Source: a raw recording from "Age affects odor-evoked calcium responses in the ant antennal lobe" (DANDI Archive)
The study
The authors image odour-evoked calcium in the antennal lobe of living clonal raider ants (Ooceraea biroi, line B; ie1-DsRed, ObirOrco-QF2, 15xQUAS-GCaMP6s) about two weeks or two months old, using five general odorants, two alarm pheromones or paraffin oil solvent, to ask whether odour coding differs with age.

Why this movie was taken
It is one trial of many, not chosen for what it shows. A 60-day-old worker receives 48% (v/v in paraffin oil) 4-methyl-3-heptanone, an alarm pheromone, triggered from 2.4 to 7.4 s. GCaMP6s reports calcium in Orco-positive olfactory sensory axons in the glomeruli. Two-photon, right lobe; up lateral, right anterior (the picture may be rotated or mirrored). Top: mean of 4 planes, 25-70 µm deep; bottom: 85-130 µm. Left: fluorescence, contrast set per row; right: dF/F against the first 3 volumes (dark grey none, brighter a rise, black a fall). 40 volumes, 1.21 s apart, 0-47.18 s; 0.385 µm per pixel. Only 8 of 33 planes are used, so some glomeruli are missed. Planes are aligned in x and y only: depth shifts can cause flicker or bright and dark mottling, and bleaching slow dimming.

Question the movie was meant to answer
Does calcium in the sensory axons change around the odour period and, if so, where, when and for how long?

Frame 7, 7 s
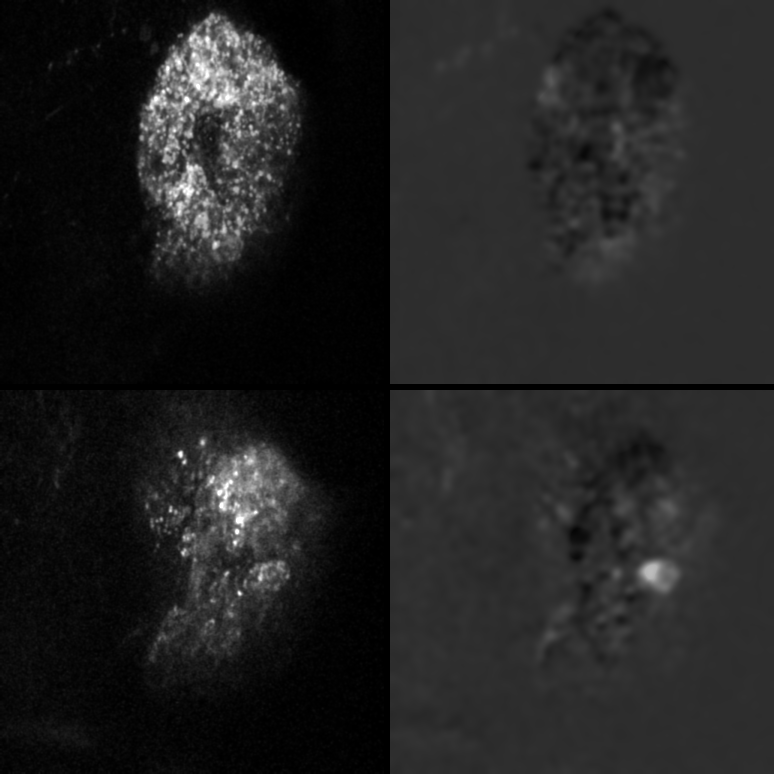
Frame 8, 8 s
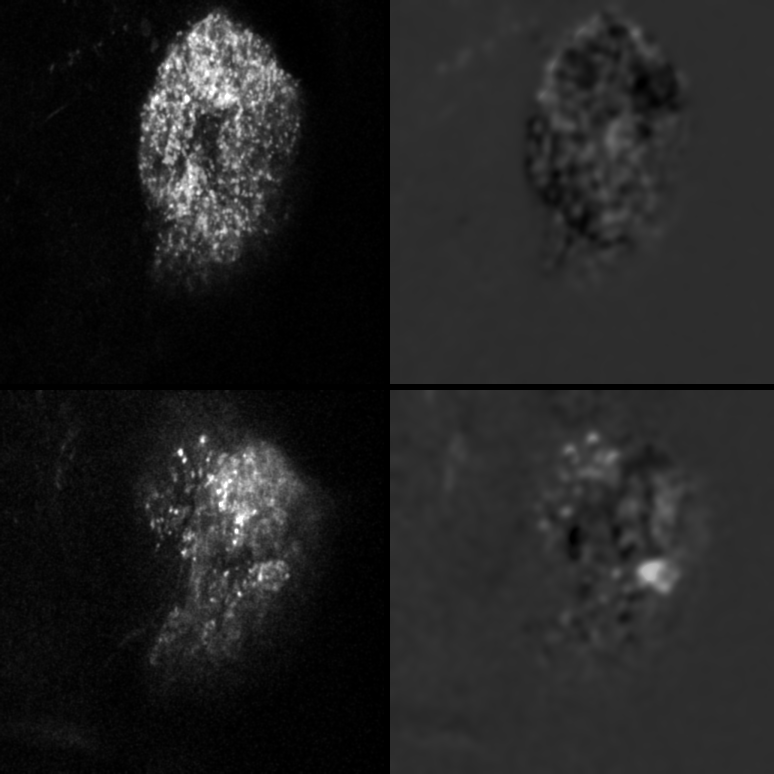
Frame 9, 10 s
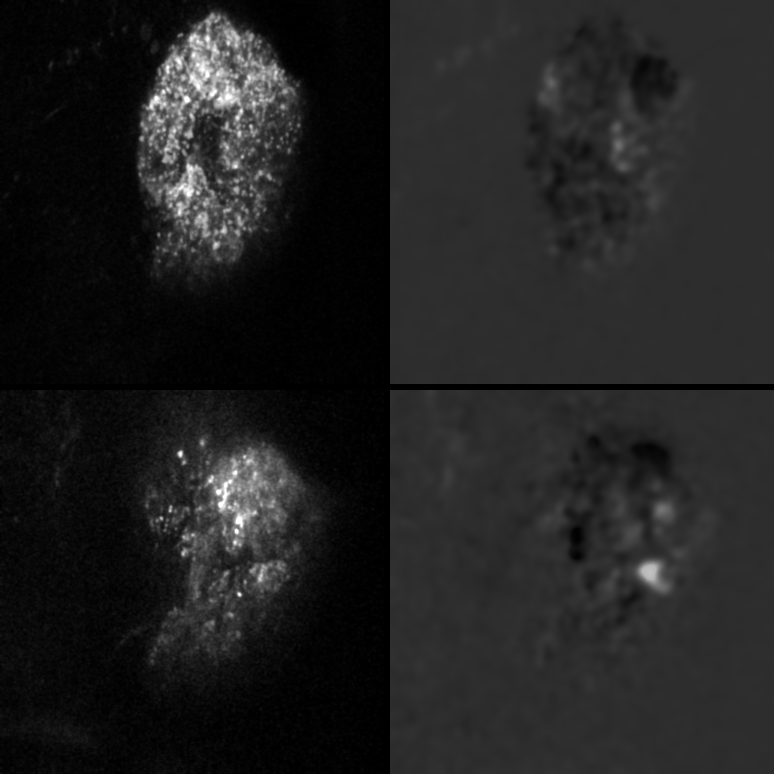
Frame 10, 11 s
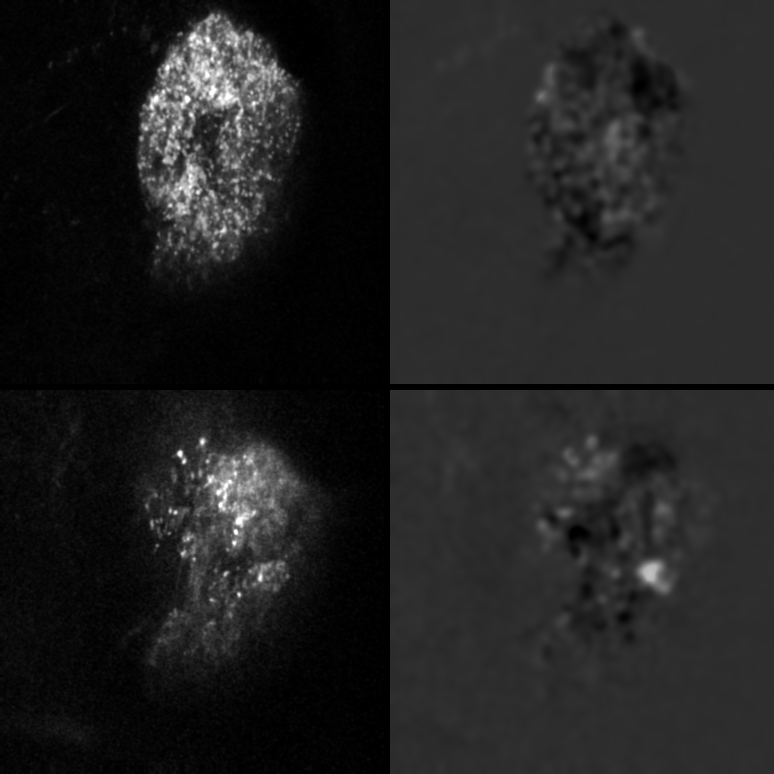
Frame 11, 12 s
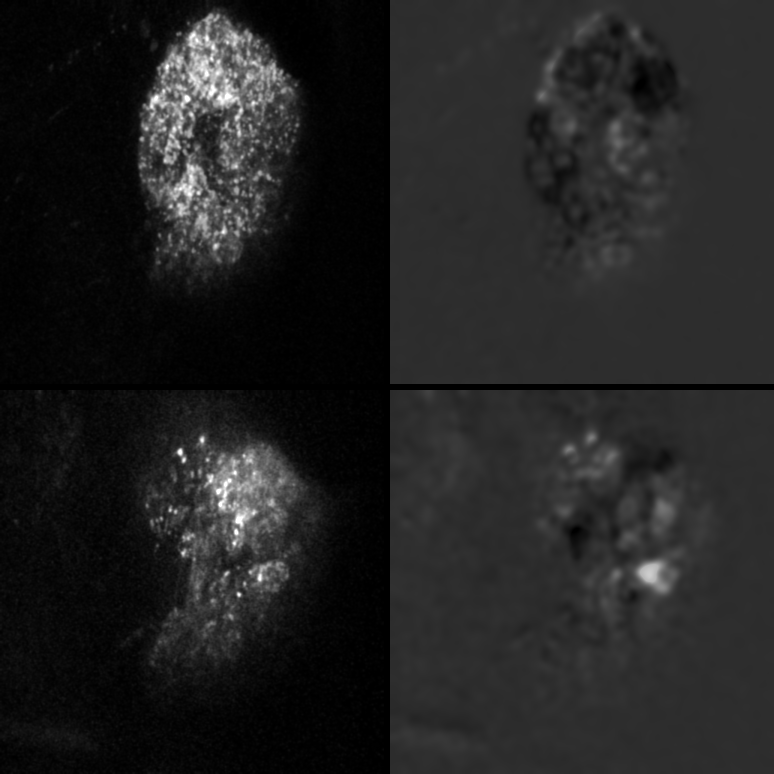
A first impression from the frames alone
Odour-locked, glomerulus-like loss of resting calcium that lasts to the end of the recording. Seen: a smooth rounded patch starts to dim at 6-7 s, is sharply defined at 10 s and 12-13 s when mottling is low, and reaches about 20% below baseline (values from the notes). It survives quiet volumes (18, 24, 29, 38 s) and moving ones, while the rest of the shallow slab dims by only about 3-6%. The notes report a fall of the same shape and place in another recording of this ant with the same odour. Known: insect olfactory neurons can be silenced by an odour, by a neighbour in the same sensillum, or by GABA at their terminals. Inference: axons with tonic firing are suppressed, so the alarm pheromone may be coded by one input going up and another going down. A rise-only analysis would miss this. A repeatable odour-locked depth shift of a glomerulus is still possible.

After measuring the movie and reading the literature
One ant odour-map patch dims and stays dim
In one older ant, a rounded patch of smell-nerve endings about 18 micrometres wide lost roughly a fifth of its glow in both recordings with an alarm scent; movement alone does not explain it, but the dimming may start before the scent arrives, so the scent is not shown to be the cause.

In 2 of 2 heptanone trials of one 60-day-old ant, a rounded area about 18 um across dims by roughly a fifth and stays dim. It is absent in 2 of 2 other old ants given the same odour and in a young ant given ethylpyrazine, and weak in this ant with heptanol.

Three needed tests could not be run: solvent, a calcium-insensitive channel, and single planes in trial order. A fourth, onset, came out against the first reader. Using all volumes the main movie gives 5.5 s (3.9-6.9). Restricted to volumes whose texture matches baseline, with a strictly pre-odour reference, the range widens to 0-6.8 s, and the repeat gives 1.2 s (0-2.6), at or before the trigger. "Odour-locked" is not established in either trial.

The dimming itself is sound. In texture-matched volumes the patch is down 15.6% and 23.3%, further than any of 300 random discs in each trial, and its granules have lost about a quarter of their contrast, again beyond every disc. They have shifted by about half a pixel or less. The same gain measure rises at the deep spot where calcium visibly increases. Could processing have produced this? Each picture averages four planes 15 um apart, aligned only in x and y. Tissue leaving one plane could dim a patch; retained texture argues against it, but single planes are needed to exclude it. Recomputing from the fluorescence panel excludes the dF/F display, and saturation is negligible. Movement does add to the late fall, which shrinks from -27% to -19% in one volume; the thin deep fall is weak and fades; upper-medial deep spots brighten as the lobe mottles; and removing motion components leaves only -7% and -14%.

The patch has an unusual resting signal: at closely matched depth, patch/lobe is 1.60 at the start of one trial and 1.00 at the start of another, outside all 400 random discs. The fall is larger where the patch starts brighter. My leading reading is therefore relaxation from an elevated state (about 45%), ahead of suppression by the odour (about 35%). That the signal is calcium, and any mechanism, are inferred.

The paper does not report this in the text read; its maximum-projection maps would hardly show a fall. The nearest known result is calcium falls in ant projection neurons (PMC2841603), with falls in fly sensory neurons (PMC5676773). Only the duration, in ant sensory axons, would be new, and only if the odour is the cause.

Decisive test: this ant's 21 odour trials and its paraffin oil trial, in time order, as 3D-registered full stacks.

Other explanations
1. Suppression of tonic sensory input by the alarm odour, about 35%. For: all-frame onset 5.5 s in the main movie, near the rising deep spot (over 15% at 4.8 s); stronger with heptanone than heptanol. Against: early onset in 0929; 0 of 2 other ants; the weak heptanol fall could reflect its dim start; no solvent trial. Receptor block, coupling within a sensillum and inhibition at terminals cannot be told apart.
2. Depth shift or local deformation as sole cause, about 12%. For: mottling tracks part of the fall; an odour step keeps only -7% (main) and -14% (0929) after motion components, and in the main movie it is collinear with motion (r -0.81); a late deep upper-medial rise. Against: texture match, gain loss beyond all 300 discs, sub-pixel shift.
3. Regional photobleaching, about 5%. For: slow, starts early, no recovery within a trial. Against: confined to one area while the rest loses 6-9%. Recovery between trials is unproven, since order is unknown.
4. Other (fluid, indicator or display effects), about 3%.

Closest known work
Nearest: PMC2841603 (opened), calcium imaging in the ant Camponotus fellah with aliphatic odours. 12% of responses were decreases, slower than rises, checked ratiometrically. Same: ant, glomerular falls, slow. Differs: projection neurons, 1 s odour, controls present.
PMC5676773 (opened): odours inhibit Drosophila sensory neurons, with inhibition confirmed by GCaMP imaging in their glomeruli. Same cell class and readout; fly, with electrical recordings.
PMC5960692 (opened): negative responses in some fly glomeruli (sensory axons or projection neurons) to acetic and propanoic acid during the stimulus. Differs in odour and duration.
PMC11265976 (opened): same method and dataset; only the tiny fall to propionic acid.
PMC9940637 (opened): Camponotus basiconic sensory neurons fire spontaneously and are electrically coupled.
PMC10334690 (id tried for the group's earlier Cell paper): not in the open collection, so not checked.
Left as new, if it is odour-driven: a fall lasting about 40 s in ant sensory axons to an alarm pheromone. That condition is not met here.

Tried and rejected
- Odour-locking: first supported in one trial, not supported in texture-matched volumes with a pre-odour baseline; dropped.
- Motion as sole cause: disfavoured by texture, gain and shift, not excluded.
- Odour step with motion components removed: ambiguous, collinear in the main movie.
- Trial order from texture similarity (0830 end to 0929 start r 0.84): not used, since depth match is not time order.
- Second dark patch near y190 x163: follows motion and also falls with heptanol; not claimed.
- Main against 0929 resting level: texture match only 0.51, so not depth-matched.

